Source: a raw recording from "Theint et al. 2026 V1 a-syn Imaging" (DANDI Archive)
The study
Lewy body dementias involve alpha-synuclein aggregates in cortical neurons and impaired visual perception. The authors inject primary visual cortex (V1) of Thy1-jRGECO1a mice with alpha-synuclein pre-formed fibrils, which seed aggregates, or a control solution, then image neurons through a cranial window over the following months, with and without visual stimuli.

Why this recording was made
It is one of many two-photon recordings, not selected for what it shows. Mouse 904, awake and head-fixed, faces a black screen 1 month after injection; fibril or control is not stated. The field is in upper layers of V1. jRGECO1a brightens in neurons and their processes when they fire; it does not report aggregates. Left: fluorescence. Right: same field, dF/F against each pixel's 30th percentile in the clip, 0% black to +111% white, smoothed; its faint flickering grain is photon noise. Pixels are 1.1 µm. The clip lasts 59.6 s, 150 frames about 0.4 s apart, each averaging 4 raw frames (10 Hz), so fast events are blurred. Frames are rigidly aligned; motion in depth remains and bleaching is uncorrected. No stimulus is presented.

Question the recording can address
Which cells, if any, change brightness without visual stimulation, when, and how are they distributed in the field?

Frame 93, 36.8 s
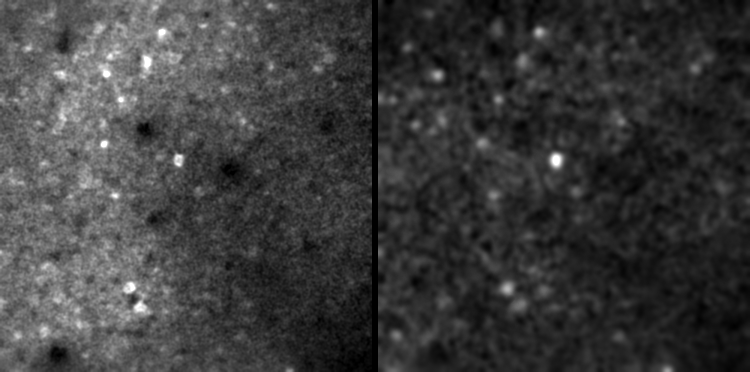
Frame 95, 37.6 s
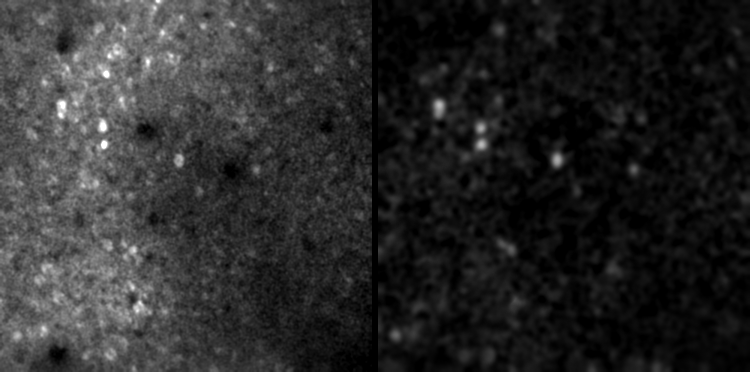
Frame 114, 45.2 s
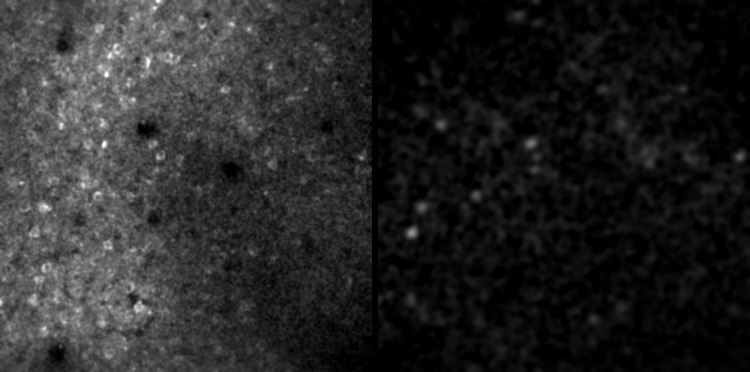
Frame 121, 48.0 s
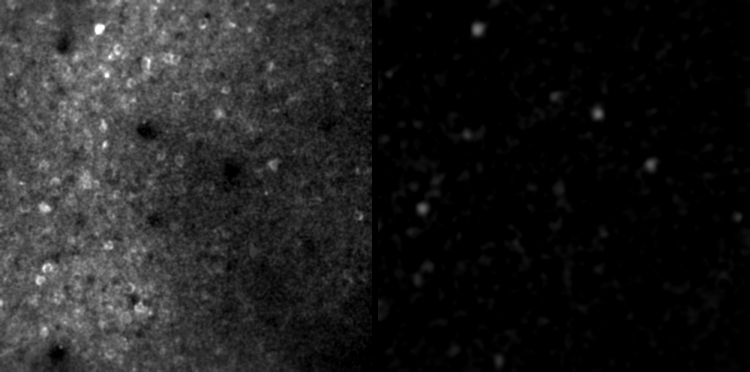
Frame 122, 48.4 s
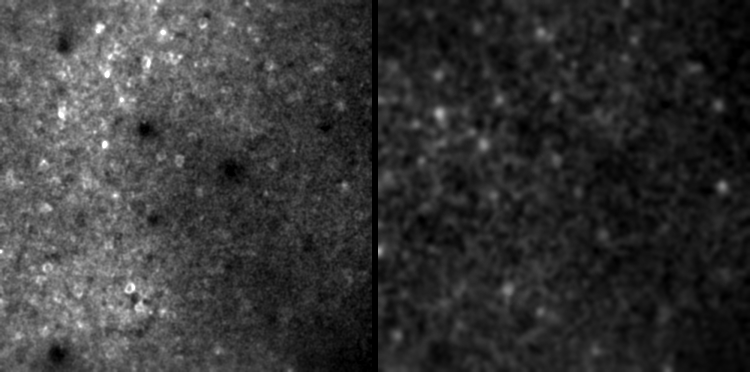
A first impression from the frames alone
Nearly the same set of scattered neurons appears in two separate field-wide events about 12 s apart. Seen: the cells raised at 36.8-37.6 s and at 48.4-49.2 s overlap strongly by position, with some members stronger in one event than the other. The notes describe each event but do not link them. At 37.6 and 49.2 s, when rings are clearer, the brighter upper-left soma, the soma left of the upper vessel and the central soma are still raised. Known: cortical populations can reactivate recurring ensembles spontaneously. Inference: this could be such an ensemble. The main rival is that both events coincide with softened rings, so the same tissue displacement could bring the same cells into the plane twice.

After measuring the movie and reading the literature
Overlapping scattered cells light up in two bursts
In one 60-second clip from one awake mouse facing a black screen, the two strongest field-wide brightenings of visual cortex shared 19 cell-sized spots (of 44 and 39 active), over three times what the spots' own activity rates predict, although more than half of each burst's spots joined only once and tissue movement is not fully excluded.

What could not be tested comes first: there is no z-stack, no behaviour record, no second movie of this field, and the injection given to mouse 904 is unstated. The result below is two events in one clip.

The mouse faced a black screen. Twice in 60 s the whole patch of visual cortex brightened abruptly, at frame 93 (+19%) and frame 122 (+15%), the two largest rises in the clip. Single cell-sized spots rose far more. Were they the same spots?

Partly, and more than expected. After local background subtraction 44 spots were active in frames 93-95 and 39 in 122-124; 19 were common, where matched draws gave 5.3 and at most 12. Choosing spots blind to the events gave the same answer: 15 of 33 and 28 (null 3.9), 13 of 32 and 26 (null 3.6), and 20 of 55 and 47 on a blind grid (null 4.4). Frames 94 and 123 share 12 spots; no distant pair exceeded 8 in 120 shuffled movies. All 6 cells named by the first reader are included. But 25 of 44 and 20 of 39 took part once only, and the tails share no more than chance allows, so 'nearly the same set' is too strong.

The serious rival is movement in depth. Event 1 is softened; event 2 is not. The shared cells average 0.018 dF/F in other poorly matched frames, against 0.28 in the events. Against my reading, the image outside event-active spots also changes similarly in the two events (correlation 0.29), event 1 overlaps modestly with displaced frames 44-46 (7 shared, null 2.9), and regressing out image components fitted on all frames leaves only 4 shared (null 1.4). A common glow is less likely: the rise at frame 59 shares no spot with event 1. Frame averaging, display and saturation do not explain a distant repeat, though a 60 s excerpt limits how well each cell's rate is known.

I infer, at about 70%, real re-recruitment of an overlapping subset of neurons. Its cause is untested: a movement or arousal change is at least as plausible as a stored ensemble.

Three other spontaneous movies gave 0 of 30 comparable pairs. Recurring spontaneous ensembles in awake mouse visual cortex are already published (PMC8376248), from longer recordings; only this instance is new. The source preprint could not be opened, so nothing here bears on alpha-synuclein.

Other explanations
1. The same depth shift twice brings the same cells into plane (about 15%). For: event 1 softened; residual and inactive-ROI correlations between events (0.29, 0.285); modest overlap of event 1 with displaced frames 43-46. Against: event 2 not softened; shared cells at baseline on average in displaced frames; inactive ROIs vary by about 0.04 dF/F against 0.28. No z-stack; a small contribution is not excluded.
2. Neuropil leaking into the same ROIs in any global rise (about 8%). For: these are the two largest rises. Against: rises at 59 and 7 (+13%, +12%) share 0 and 8 with event 1, nulls 8.0 and 5.2; 19 remain shared (null 4.4) after regressing neuropil and structural match. A neuropil pattern specific to these two events is not excluded.
3. Processing (about 3%). Averaging 4 raw frames blurs fast events and could merge successive activations, but adds no distant repeat; rigid alignment leaves within-frame and depth motion; traces came from the left panel, so the right panel's percentile baseline and smoothing play no part. Saturation is 0.10-0.15% of pixels in event frames; the compared frames are not duplicates (mean difference 11.8 grey levels). Excerpting 600 of 3000 raw frames means rates come from 60 s, so recurrence may be misjudged.
4. Chance or picking a striking pair (<2%): familywise nulls.
5. Behaviour-driven cells versus an internal ensemble: both fit the best explanation; not separable here.
6. Fibril-driven synchrony: untestable; treatment of mouse 904 unstated.

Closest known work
Nearest, PMC8376248 (passages opened; Perez-Ortega 2021): spontaneous ensembles recur in layer 2/3 of awake mouse visual cortex, found with shuffles and Jaccard similarity, with locomotion examined. Same: recurring coactive sets without a changing stimulus. Differs: GCaMP6, static blue screen, 5 min sessions tracked over weeks; here one 60 s clip, two events, black screen, jRGECO1a. What is left as new: only this instance and the link to the two largest field-wide rises. It cites Miller 2014 for evoked ensembles pre-existing in spontaneous activity; Miller was not opened.
PMC8643497 (passages opened): fibril-seeded mice show raised pairwise correlation in somatosensory cortex during whisking, not in stationary epochs. Differs: area, seeding site, no recurring-set test seen in the passages read.
PMC7318612 (passages opened): axial shifts of several microns during locomotion in awake mouse V1 change synaptic fluorescence; makes the motion rival serious, though larger structures are affected less.
PMC10620084 (abstract only): mentions brain-wide modulation by spontaneous movement in mice, including V1.

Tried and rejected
Circular-shift nulls alone destroy field-wide timing. A first margin-preserving null on 3-frame windows gave mean 12.9, max 18 against 19, but its windows were larger (about 57 vs 44 and 39); with Jaccard, observed 0.30 against null mean 0.135, max 0.204, and size-matched single frames were used as the main test.
In raw (not cell-normalised) pattern correlation the pair is also first, but pairs such as 50 vs 130 (0.56) come close; by window Jaccard it ranks 6th of 9316 and by window overlap 2nd, the higher ones including its own neighbours and 45 vs 95 (0.34).
Repeated order: onset correlation 0.29 over 3 time bins, uninformative. Standing assembly: at most 5 of 19 coactive elsewhere; pair correlation 0.047 against null 95% range -0.009 to 0.038, marginal.
Second overlap: frames 45 and 96 share 11; both match the mean poorly, so it may be motion or another recurring set; not resolved.
Frames 128-130 share 12 with event 2 (null 3.2) only about 2 s later, so not counted as a third repeat. Grating movies were not opened because stimuli would confound the test.

